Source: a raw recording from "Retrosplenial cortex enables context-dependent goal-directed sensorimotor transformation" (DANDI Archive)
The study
Thirsty head-fixed mice learn to lick for water within 1 s of a 3 ms single-whisker deflection, but only during one of two background noises, alternating every 20 trials; licking after a tone is always rewarded. The authors ask how context changes cortical activity flow from sensation to movement.

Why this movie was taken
It is one excerpt from many imaging sessions, not chosen for its content. Awake mouse RD055, left dorsal cortex through cleared skull, widefield; single cells unresolved. Marker: GCaMP6f, layer 2/3 excitatory neurons (line inferred); brighter means more population calcium, but blood volume also alters brightness. One dF/F panel, relative to each pixel's 25th percentile, -1.6% (black) to +4.7% (white); no haemodynamic, motion or bleaching correction. 200 frames, 0-29.85 s, 15 raw frames averaged per frame (0.15 s). Anterior right, lateral up, midline at bottom; top right is outside the brain. Approximate atlas positions (x from left, y from top, %): whisker S1 (36,42), whisker S2 (34,26), auditory (26,18), tongue/jaw S1 (61,41), tongue/jaw M1 (74,52), anterolateral motor (80,66), whisker M1/M2 (70,81), retrosplenial (43,90). Brown noise, whisker unrewarded. Whisker deflections: 2.9 s (first lick ~3.4), 9.9 s (~10.5), 20.3 s (no lick response); no-stimulus trial 28.6 s (no lick response). No water; other movements unlisted.

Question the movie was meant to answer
Where and when does cortical signal change around whisker deflections with and without licking, and at other times?

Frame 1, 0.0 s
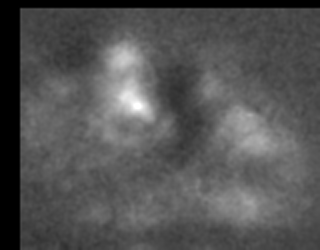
Layer 2/3 excitatory neurons across the left dorsal cortex report their population calcium through GCaMP6f, which lags and smooths their spiking. A whisker deflection normally reaches whisker S1 through brainstem and thalamus, and S1 excites whisker S2 and whisker motor cortex through long-range axons. In other work on trained mice, licking recruits tongue/jaw motor and anterolateral motor cortex. Here the brown noise means that a deflection earns no water, so the coming trials probe how far a brief touch signal travels when licking is unprofitable, and what differs when the mouse licks anyway.

The cortex is already active 2.9 s before the first deflection. Whisker S1 holds a small, intense focus, whisker S2 a second distinct patch lateral to it, and weaker patches lie near whisker M1/M2 and around tongue/jaw M1. This pattern matches the connected whisker network, so the mouse is probably whisking or touching something with its whiskers, perhaps with some facial movement; spontaneous activity could also produce it. Cortex between whisker S1 and the anterior patches is comparatively quiet. One frame cannot show which area led, and uncorrected blood volume may shape the weaker contrasts, but such a compact S1 focus is more likely neuronal.

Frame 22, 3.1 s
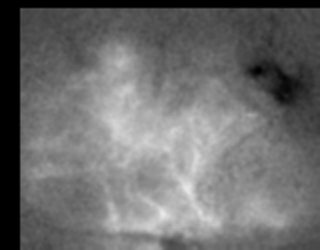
The first whisker deflection, 0.2 s ago, first raises whisker S1 and S2 and is then overtaken by a broad rise across the hemisphere. The cortex had nearly settled just before it: the opening S1 and S2 activity was gone within 0.6 s while tongue/jaw M1 climbed to a peak at 0.8 s, then a medial patch, probably limb and trunk sensorimotor cortex, and later a weak tongue/jaw patch rose and faded.

In the first 0.15 s bin after the touch, at 3.0 s, S1 gains about 1.8% dF/F and S2 1.5%, more than any other area, as expected if touch drove S1 and its partner. By 3.1 s signal has also risen near whisker M1/M2 and over medial and retrosplenial cortex. Tongue/jaw M1 does not stand out, although the first lick is only about 0.3 s away.

Widespread excitation from arousal or body movement could add to the sensory response. However, the bright midline and vessel branches and a dark patch at the anterolateral edge cannot be read as neuronal firing. Their abrupt appearance suggests brain movement more than slow blood-volume change, and similar changes occur around licking in a calcium-insensitive GFP mouse from this dataset, so the spread of calcium is uncertain.

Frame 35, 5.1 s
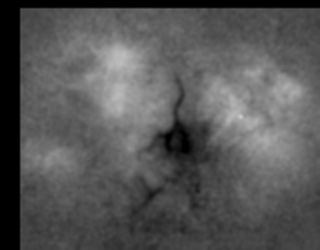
After the unrewarded lick at about 3.4 s, the strongest calcium rise is not in tongue/jaw cortex but in medial sensorimotor cortex, probably limb and trunk areas. There the GCaMP6f signal fills the display range by 3.8 s, contracts to a patch medial to whisker S1 and is gone by 5.1 s. This suggests that the mouse moved its body as well as its tongue. Whisker S2 stays raised throughout, S1 regains signal, and tongue/jaw cortex brightens from about 4.7 s, perhaps with further licking or facial movement. A two-lobed bright patch at the anterolateral edge occupies the site of the earlier dark patch, so it probably reports brain movement in the other direction rather than frontal firing.

The dark branching tree appearing from about 4.0 s is probably arterial dilation: active neurons and astrocytes signal to vessel muscle, and the extra haemoglobin absorbs light. It darkens first over face cortex and the anterior border of S1, deepest near 4.5 s, then over limb cortex by 5.1 s, about a second after the limb burst. The medial part fits local coupling; the lateral trunk, beside rather than over the burst, may reflect dilation spreading upstream or the earlier touch response. Fading calcium may also unmask the medial branches, so the darkness does not show inhibited neurons. The anterolateral dark patch vanished between 3.8 and 4.2 s, supporting brain movement around the lick.

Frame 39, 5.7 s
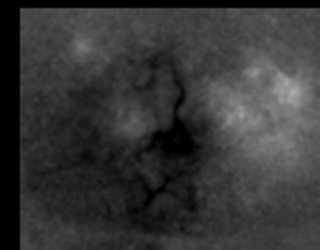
Posterior and somatosensory cortex falls quiet while tongue/jaw motor cortex stays moderately active, so the network is no longer rising and falling as one. Whisker S1 and S2 are broadly raised until about 5.3 s, then lose most of their signal within 0.45 s. This leaves a weak patch at the medial-anterior edge of S1 and a small focus near auditory cortex. So steep a fall fits neurons ceasing to fire together and GCaMP6f releasing calcium. Tongue/jaw M1 fades only partly, probably sustained by orofacial movement or its planning, though no licks are listed here. The brighter patch anterolateral to it again fills the site of the movement-linked dark patch, so it is not good evidence of frontal firing. Brief posterior and retrosplenial patches have also gone.

Blood probably deepens the contrast: the medial vessel tree darkens further, and new branches emerge from 5.4 s anterior to S1 and S2, consistent with dilation following their earlier activity. The wider posterior darkening by 5.7 s may combine falling calcium with haemoglobin absorption, so it does not demonstrate active inhibition.

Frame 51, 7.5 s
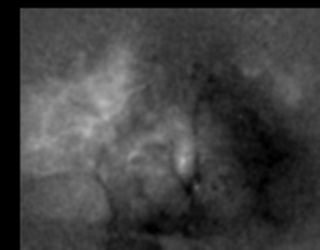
Cortical activity shifts from frontal to posterior areas with no listed stimulus or lick, pointing to ongoing behaviour or a change in internal state. Between 5.7 and 6.3 s, frontal activity spreads medially around tongue/jaw M1 and anterolateral motor cortex toward whisker M1/M2, while a patch near tongue/jaw S1 also rises. From 6.6 s, retrosplenial-adjacent and posterolateral cortex, probably visual and association areas, join in while frontal signal persists. Frontal cortex then falls sharply after 6.9 s, perhaps as facial movement ends; by 7.5 s posterior signal reaches S2 and the posterior edge of S1, and a limb-cortex focus enlarges.

The limb arterial tree fades as the medial cortex brightens, consistent with dilation reversing after the earlier activity. The frontal darkening probably combines falling calcium with delayed blood inflow. Bright vessel-like branches posteriorly suggest that reduced blood absorption or slight brain movement enhances that rise, so this reversal does not establish that one region inhibits the other.

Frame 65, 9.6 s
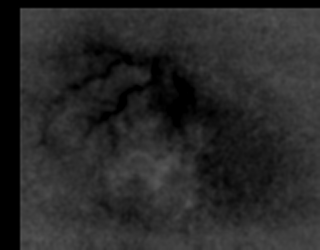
Face and frontal cortex burst together without a listed stimulus or lick, then the network quiets before the second deflection. Face and tongue/jaw sensory cortex first brighten for about 0.3 s at 7.8-8.0 s, as S1 peaks, but by 8.4 s frontal darkness has returned; posterior signal fades more gradually. A patch anterior to S1 and S2 then appears at 8.6 s and by 8.7 s becomes the strongest signal of the interval, spanning face cortex to tongue/jaw S1, with a separate focus over anterolateral motor cortex in the same bin. This fits facial or tongue movement, possibly an unlisted lick; planning without movement is also possible.

Both patches have collapsed by 9.0 s, probably as neurons stop firing together. At 9.2 s the midline edge and vessel branches brighten for a single bin while the anterolateral dark patch returns, the combination seen around the first lick, so a brief unlisted movement probably shifted the brain.

Branches consistent with middle cerebral artery darken at 9.3 s and strongly by 9.6 s, across S1, S2 and the recent face patch, consistent with dilation lagging local activity. The second deflection will therefore reach whisker cortex when neurons appear quieter, but rising blood absorption could hide part of the response.

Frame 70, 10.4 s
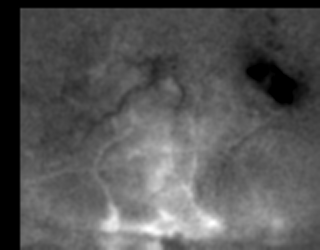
The second deflection again evokes a whisker response, followed by a broader change as the mouse approaches its unrewarded lick. The stimulus-time bin, averaged over 0.15 s, shows S2 rising with weaker S1 and a patch posterior to S1; by 10.1 s S1 and S2 are both clear, having gained about 1.5-1.8% dF/F from a darkened start. This fits thalamic drive and S1-S2 exchange, but dilated arteries could mask S1, so S2's apparent lead does not establish order.

By 10.2 s the whisker patches become less distinct as signal spreads medially, and by 10.4 s medial sensorimotor cortex is strongly raised, while tongue/jaw M1 forms no distinct focus. Body movement or arousal before licking probably contributes.

The midline edge and vessel-like branches brighten together, and the anterolateral dark patch returns before the lick, as in the first trial. This implies brain movement or altered blood absorption, so the midline rise is not a reliable neuronal measure. The arterial tree fades too fast to attribute to constriction alone.

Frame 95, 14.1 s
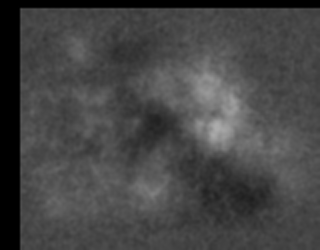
After the second unrewarded lick, at about 10.5 s, tongue/jaw sensory cortex becomes active: a patch spans tongue/jaw S1 by 10.9 s. It probably carries feedback from the moving tongue, perhaps with motor drive, and is a more distinct patch than after the first lick. The midline brightness collapses by 10.9 s and the anterolateral dark patch fades, supporting brain movement as a contributor.

By 11.6 s activity has left tongue/jaw S1 for a patch anterior to S2, probably face cortex, and for posterior, probably visual, cortex; face and tongue/jaw S1 rise again at 11.9 s, with frontal cortex. Posterior cortex flares at 12.3 s, dips, and peaks higher at 12.8 s. In this second flare it is joined from 12.6 s by whisker S1, a focus anteromedial to it (probably limb cortex) and broad frontal cortex, fitting a new movement or arousal episode without a listed deflection. By 13.2-13.5 s the activity narrows to an intense tongue/jaw focus. That focus is gone by 13.8 s; a separate face patch follows at 14.0 s and tongue/jaw signal returns by 14.1 s, so these are repeated short bouts, perhaps of unlisted licking or facial movement, rather than sustained firing.

Darkness at 14.1 s over whisker M1/M2 and beside S1 follows their activity by about a second, so delayed blood inflow probably adds to falling calcium.

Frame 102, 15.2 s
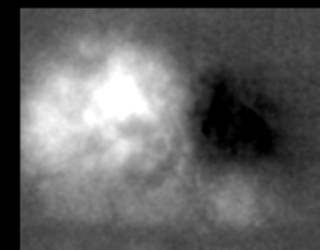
A strong, unlisted whisker-network event begins at 15.2 s, much larger than the responses to the deflections. Signal at the S1-S2 border climbs to the display limit within about 0.15 s, while posterior, probably visual, cortex and a separate patch at whisker M1/M2 also rise. A spontaneous whisking bout or self-generated touch, with arousal, would explain this. The speed and the discrete motor patch favour synchronous firing over blood-volume change.

It follows a brief reorganisation: face cortex anterior to S2 rises at 14.3-14.4 s, posterior cortex flares twice, at 14.4 and 14.7 s, and both weaken by 14.8 s. A small focus near auditory cortex brightens by 15.0 s, possibly to sound, although nothing is listed.

Tongue/jaw cortex shows dark vessel lines while still bright at 14.4 s and darkens overall from 14.6 s, about a second after its 13.5 s peak, as expected of arterial dilation as calcium falls. Yet adjoining bright and dark spots at 14.8 s and abrupt deepening by 15.0 s suggest that brain movement contributes; inhibition is not established.

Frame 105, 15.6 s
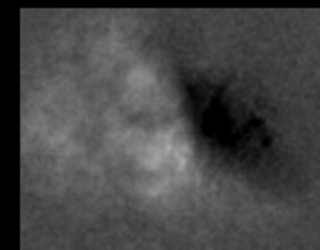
The whisker-network event ends almost as quickly as it began, and what remains of it shifts anteriorly and medially. Posterior, probably visual, cortex loses much of its signal within 0.15 s, while the S1-S2 focus shrinks from saturation to two small hotspots. By 15.5 s the strongest signal lies at the anterior edge of S1 and S2, toward face cortex, and a streak at the anteromedial border has risen. At 15.6 s the main remnant is a modest patch anteromedial to S1, probably limb cortex. Because these later sites brighten as S1-S2 fades, uneven decay alone is not enough; a whisking bout passing into face and limb movement would fit, as would a spontaneous travelling wave.

The M1/M2 patch outlasts the posterior signal but is nearly gone by 15.6 s. So rapid a collapse fits neurons ceasing to fire together, at GCaMP6f's decay speed. The tongue/jaw darkness begins to lift anteriorly, as expected if earlier dilation is reversing.

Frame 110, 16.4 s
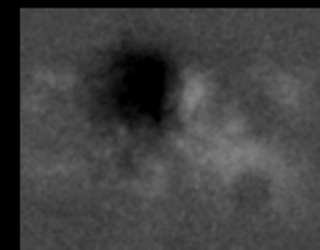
Activity passes from whisker and posterior cortex to orofacial cortex, with no listed stimulus or lick. The limb remnant fades by 15.8 s while whisker M1/M2 regains modest signal; by 15.9 s an arc of calcium runs from S2 through face cortex to tongue/jaw S1. The arc breaks up at 16.1 s as posterolateral, probably visual or association, foci peak, and nearly all of it collapses by 16.2 s. At 16.4 s a focus beside tongue/jaw S1 and a band from tongue/jaw M1 toward anterolateral motor cortex rise, probably with facial or tongue movement; lifting blood absorption may exaggerate this.

The deep darkness just anterior to the S1-S2 border follows the 15.2 s saturation by about a second, as expected of arterial dilation. However, most of it appears within 0.15 s as the arc vanishes, so falling calcium and perhaps brain movement contribute; inhibition is not shown. The tongue/jaw darkness eases, spreads again at 16.1 s, then largely clears, too irregular for smooth vessel recovery alone.

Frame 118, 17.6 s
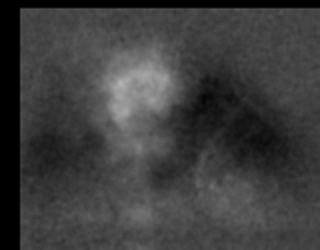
The whisker network re-engages with no listed stimulus, just after an orofacial bout ends. Between 16.5 and 16.8 s, calcium rises in anterolateral motor cortex and then spreads through tongue/jaw S1 and M1, probably with licking or facial movement, and by 17.0 s it has mostly collapsed. S1-S2 signal emerges by 17.4 s; by 17.6 s it covers both areas, with weaker rises at whisker M1/M2 and near retrosplenial cortex, consistent with another whisking bout.

The darkness over S1-S2 deepens until 17.0 s alongside a separate patch at whisker M1/M2. Both sites were active at 15.2 s, which strengthens the case for delayed arterial dilation over brain movement alone. However, its reversal after 17.1 s is too fast for vessel recovery alone. Renewed firing probably adds calcium signal; rebound from a quiet state is possible, but inhibition remains unproven. New darkness over tongue/jaw cortex similarly follows its 16.8 s activity, probably combining inflowing blood with falling calcium.

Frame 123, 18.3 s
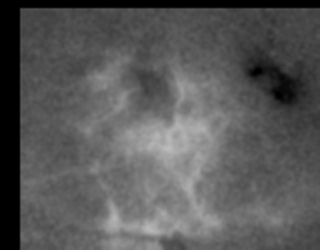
A body movement, with no listed deflection, probably begins around 18.1 s and recruits medial sensorimotor cortex. The whisker-network episode ends first: S1-S2 calcium falls steeply by 17.7 s, leaving small foci near auditory cortex and, by 18.0 s, at the posterior S1-S2 border. A limb-cortex patch anteromedial to S1 emerges at 18.0 s, then expands and strengthens through 18.3 s. Because it precedes the hemisphere-wide jump, neuronal firing is likely, perhaps motor drive followed by feedback from the limbs.

At 18.1 s the midline edge and vessel branches brighten and the anterolateral dark patch appears, all within 0.15 s. The same combination accompanied both licked trials and flickered at 9.2 s, so it does not need a deflection; around licking it also appears in a GFP mouse from this dataset, so it does not need calcium either. It probably marks vigorous movement, possibly including an unlisted lick, that shifts the brain. This strengthens the earlier caution: much of the later, broad change in those trials was probably movement-related rather than touch-driven.

The darkness persisting at the anterior S1-S2 border probably reflects earlier dilation and falling calcium; the tongue/jaw darkness clears too abruptly for vessel recovery alone.

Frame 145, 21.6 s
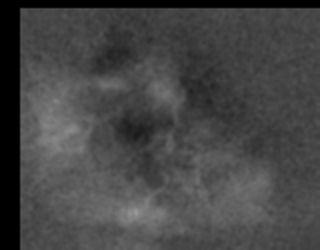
The third deflection, at 20.3 s, arrives during a whisker burst already under way and adds no separable touch response. After the 18.3 s limb episode ended, face cortex flared near 19.1 s, an auditory focus and weak frontal signal followed at 19.4 s, and S1 and S2 rose together from 19.7 s. S1 then reaches the display limit at 20.1 s beside a second bright patch in face cortex, so its peak precedes the touch. Across the deflection S1 loses signal, and by 20.6 s face cortex does too, while calcium builds in tongue/jaw S1, then tongue/jaw M1 and anterolateral motor cortex. A whisking or facial bout with arousal would explain this sequence; a small touch response could be hidden within it.

Unlike in the licked trials, the midline edge and anterolateral dark patch do not reappear, so large brain movement is less likely. Orofacial cortex can thus be strongly engaged without a listed lick, perhaps with a withheld or undetected facial movement.

By 21.0 s S2 and face cortex have dropped while lateral frontal signal lingers. Posterior, probably visual, cortex flares strongly at 21.3 s as tongue/jaw S1 briefly returns. By 21.6 s it has weakened and a retrosplenial patch remains. Darkness appears lateral to S2 and medial to S1 from about 21.2 s, a second after the whisker peak, consistent with delayed dilation plus falling calcium.

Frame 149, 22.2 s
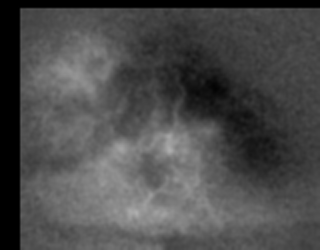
Activity moves from posterior cortex to medial sensorimotor cortex about 1.5 s after the third deflection, too late for a direct touch response. Posterior, probably visual, cortex flares at 21.8 s alongside a probable limb-cortex patch, then collapses by 21.9 s while the limb patch persists. By 22.1 s an intense focus medial to whisker S1, probably trunk or limb cortex, joins a broad medial rise and signal near auditory cortex. The foci have weakened by 22.2 s, but medial signal reaches toward retrosplenial cortex. A postural movement without licking could explain this; spontaneous activity could too.

Darkness grows over tongue/jaw S1 and extends toward anterolateral motor cortex, along the frontal territory active at 20.6-21.0 s. That match and its lag support arterial dilation plus falling calcium. Darkness over S1-S2 instead deepens at 21.9 s and partly lifts within 0.15 s, too fast for vessel recovery alone; renewed firing or slight brain movement probably contributes. The midline edge stays dark, so a large shift like those with licking is less likely.

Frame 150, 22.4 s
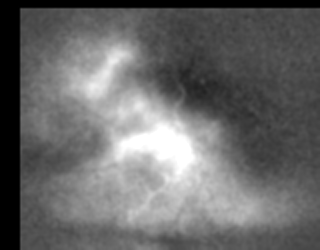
Medial sensorimotor cortex now fires far more strongly than after the initial weakening at 22.2 s, probably as the mouse moves its limbs or trunk. Within 0.15 s, two weak foci medial to whisker S1 have become one arc over probable limb cortex that fills the display range. At the same time, a narrow streak brightens through S2 and along the posterior S1-S2 border. Whisker S1 and S2 each gain about 2.5% dF/F and whisker M1/M2 nearly 2%, close to the limb gain of about 3%, so the whisker network is recruited together with the limb areas. In other work, S2 also carries a body map linked to limb S1, so limb feedback could engage both sites; whisking or spontaneous activity could contribute. This comes about 2 s after the deflection, so it is unlikely to be a direct touch response.

The speed and discrete shapes favour synchronous firing over blood-volume change. The midline edge remains dark, so a large brain shift is again less likely. Orofacial cortex stays comparatively dark, consistent with body movement without licking. The darkness over S1 has largely gone, more likely overtaken by calcium signal than reversed by vessel constriction.

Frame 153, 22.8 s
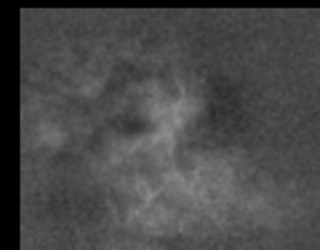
The limb-cortex burst ends within about 0.3 s, and its signal shifts toward face cortex as it goes. At 22.5 s the brightest arc has lost its anteromedial end, while calcium rises along the anterior edge of whisker S1. By 22.6 s only a band remains, running from limb cortex along the S1 border toward face cortex. The band enters cortex that had been darker, so uneven decay alone is not enough. Movement passing from the limbs to the face would fit the body map, as would a travelling wave. The S2 streak shrinks to its posterior-medial end, and medial and M1/M2 signal fades more gradually.

The steep drop after 22.5 s is at least as fast as GCaMP6f normally decays, so blood absorption or slight brain movement probably adds to neurons ceasing to fire. By 22.8 s darkness reappears at the medial edge of S1, supporting the idea that calcium had masked it. Orofacial darkness meanwhile eases, consistent with dilation reversing.

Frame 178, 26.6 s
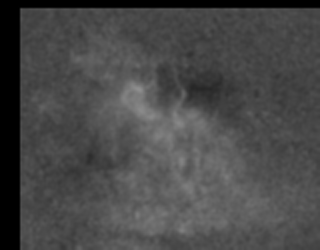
Orofacial cortex takes over from limb cortex and leads about three seconds of activity, with no listed stimulus or lick. By 23.4 s S2 and lateral face cortex are raised, and the signal runs along lateral tongue/jaw cortex at 23.9-24.0 s. At 24.2-24.6 s a bright two-lobed patch at the anterolateral brain edge fills the site that darkened with licking, beside a modest limb-cortex rise. This probably reports a body movement shifting the brain the other way, not frontal firing. A moderate face band and a patch near anterolateral motor cortex then rise at 25.4-25.5 s, perhaps with grooming-like or other facial movement.

The main event follows: as posterior visual cortex and small auditory and medial foci join, an intense focus forms at the tongue/jaw S1-M1 border at 26.1 s, and S1-S2 flares beside it at 26.3 s. Orofacial movement joined by whisking would fit. Both fade within 0.3 s; by 26.6 s frontal signal has collapsed, leaving a weak S1-S2 focus and diffuse medial activity.

Darkness replaces the limb burst by 23.4 s, spreads along branching vessels, and largely lifts by 25.9 s, a course consistent with arterial dilation and recovery. Face cortex similarly darkens by 26.6 s, about a second after its peak. Calcium decline also contributes, so neither dark patch demonstrates inhibition.

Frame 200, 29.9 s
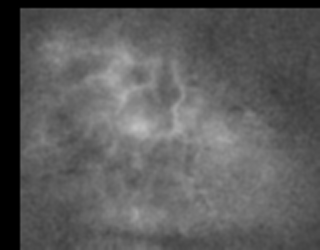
The no-stimulus trial ends with broad cortical activity but neither deflection nor lick, the movie's clearest sign that such spread needs no touch. Before it, activity is nearly gone by 27.2 s apart from a brief face focus at 27.3 s. The midline edge and vessel branches brighten at 27.5 s, then probable limb and trunk cortex bursts at 27.6 s, consistent with body movement, and collapses by 28.2 s. A bright patch at the anterolateral brain edge appears with it and outlasts it. Brain movement is likelier there than firing, opposite in direction to that at licking, and it may inflate the medial burst.

Weak lateral face signal at 28.2 s shifts to tongue/jaw cortex by 28.8-29.1 s. A medial S1 focus emerges by 29.3 s, and within 0.15 s face cortex and S1 burst strongly, peaking at 29.4-29.6 s, about 0.8 s into the trial and perhaps with whisking or arousal. By 29.9 s they are fading while S2, auditory and frontal cortex remain broadly raised.

Darkness replaces the limb burst by 28.2 s but is soon deepest over S1 and posterior cortex, outside it, so delayed dilation explains only part. It contracts by 29.3 s and lifts by 29.9 s. The bright vessel branches suggest that reduced absorption or slight brain movement exaggerates the final rise.

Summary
Whisker touch normally reaches S1 through the thalamus, then S2 and motor cortex, where movement and arousal signals also converge. Here GCaMP6f reported recurring activity episodes, most without a listed stimulus. A compact S1-S2 pattern opened the movie (0.0 s). The first deflection (2.9 s) raised S1 and S2 most at 3.0 s; a broad rise followed at 3.1 s, and a medial burst after the lick (3.8 s). The second (9.9 s) gave distinct S1-S2 signal by 10.1 s, then medial spread, and tongue/jaw S1 activity after the lick (10.9 s). The third (20.3 s), without a lick, fell in a burst that had already peaked in S1 (20.1 s) and was passing to orofacial cortex (20.6 s). Unlisted events included a whisker-network burst beyond the display range (15.2 s), face and tongue/jaw bursts (8.7, 13.5, 26.1 s) and probable limb bursts (22.4, 27.6 s), plausibly from self-generated movement. Branching darkness often followed local activity by about a second (4.5, 9.6 s), consistent with arterial dilation. A face-S1 burst (29.4 s) and broad activity closed the no-stimulus trial.

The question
Partly. S1 and S2 rose by about 1.5-1.8% dF/F within 0.2 s of the first two deflections, more than other areas. The third added no separable rise: S1 was already active and falling. Both licked trials added broad medial signal before the lick (3.1, 10.4 s), but midline and anterolateral-edge changes suggest brain movement. Similar changes appeared without a listed event (9.2, 18.1 s) and around licks in a GFP mouse, whereas another recording of this mouse, with a deflection and no lick, gave a focal S1 rise without them. Tongue/jaw S1 was clear after the second lick (10.9 s), yet orofacial cortex was also strong without a lick (20.6 s). Spread therefore neither requires touch (29.9 s) nor predicts licking. Three deflections, 0.15 s bins, uncorrected blood signals and no rewarded context prevent conclusions about order, causation or context.

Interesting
1. Whisker cortex was more active at 15.2 s, without a listed stimulus, than after either of the first two deflections. Self-generated whisking or touch could engage it more strongly than a 3 ms deflection. The event is clear, its cause uncertain. Whisker video aligned with faster imaging, and trimming the whiskers, would separate touch from internal drive.

2. Probable limb cortex activity was followed by face or tongue/jaw activity (12.9-13.5 s; 22.4-22.6 s; more weakly 27.6-28.2 s). This could reflect a limb-to-face movement sequence or a travelling wave. Confidence is low to moderate, with few repeats and approximate areas. Body tracking and time-lag analysis across many bouts, including movement-free periods, would test it.

3. The same vessel-like branches near S1-S2 are dark at 9.6 s and bright at 29.9 s. Dilation, then below-baseline blood volume, could explain this, as could slight brain movement; a reference level lowered by earlier dark episodes would add a little brightness. Delayed dilation is likely, since dark branches also follow licking in the GFP mouse; the bright reversal is uncertain. Calcium-independent illumination, vessel-diameter imaging and motion registration would distinguish them.

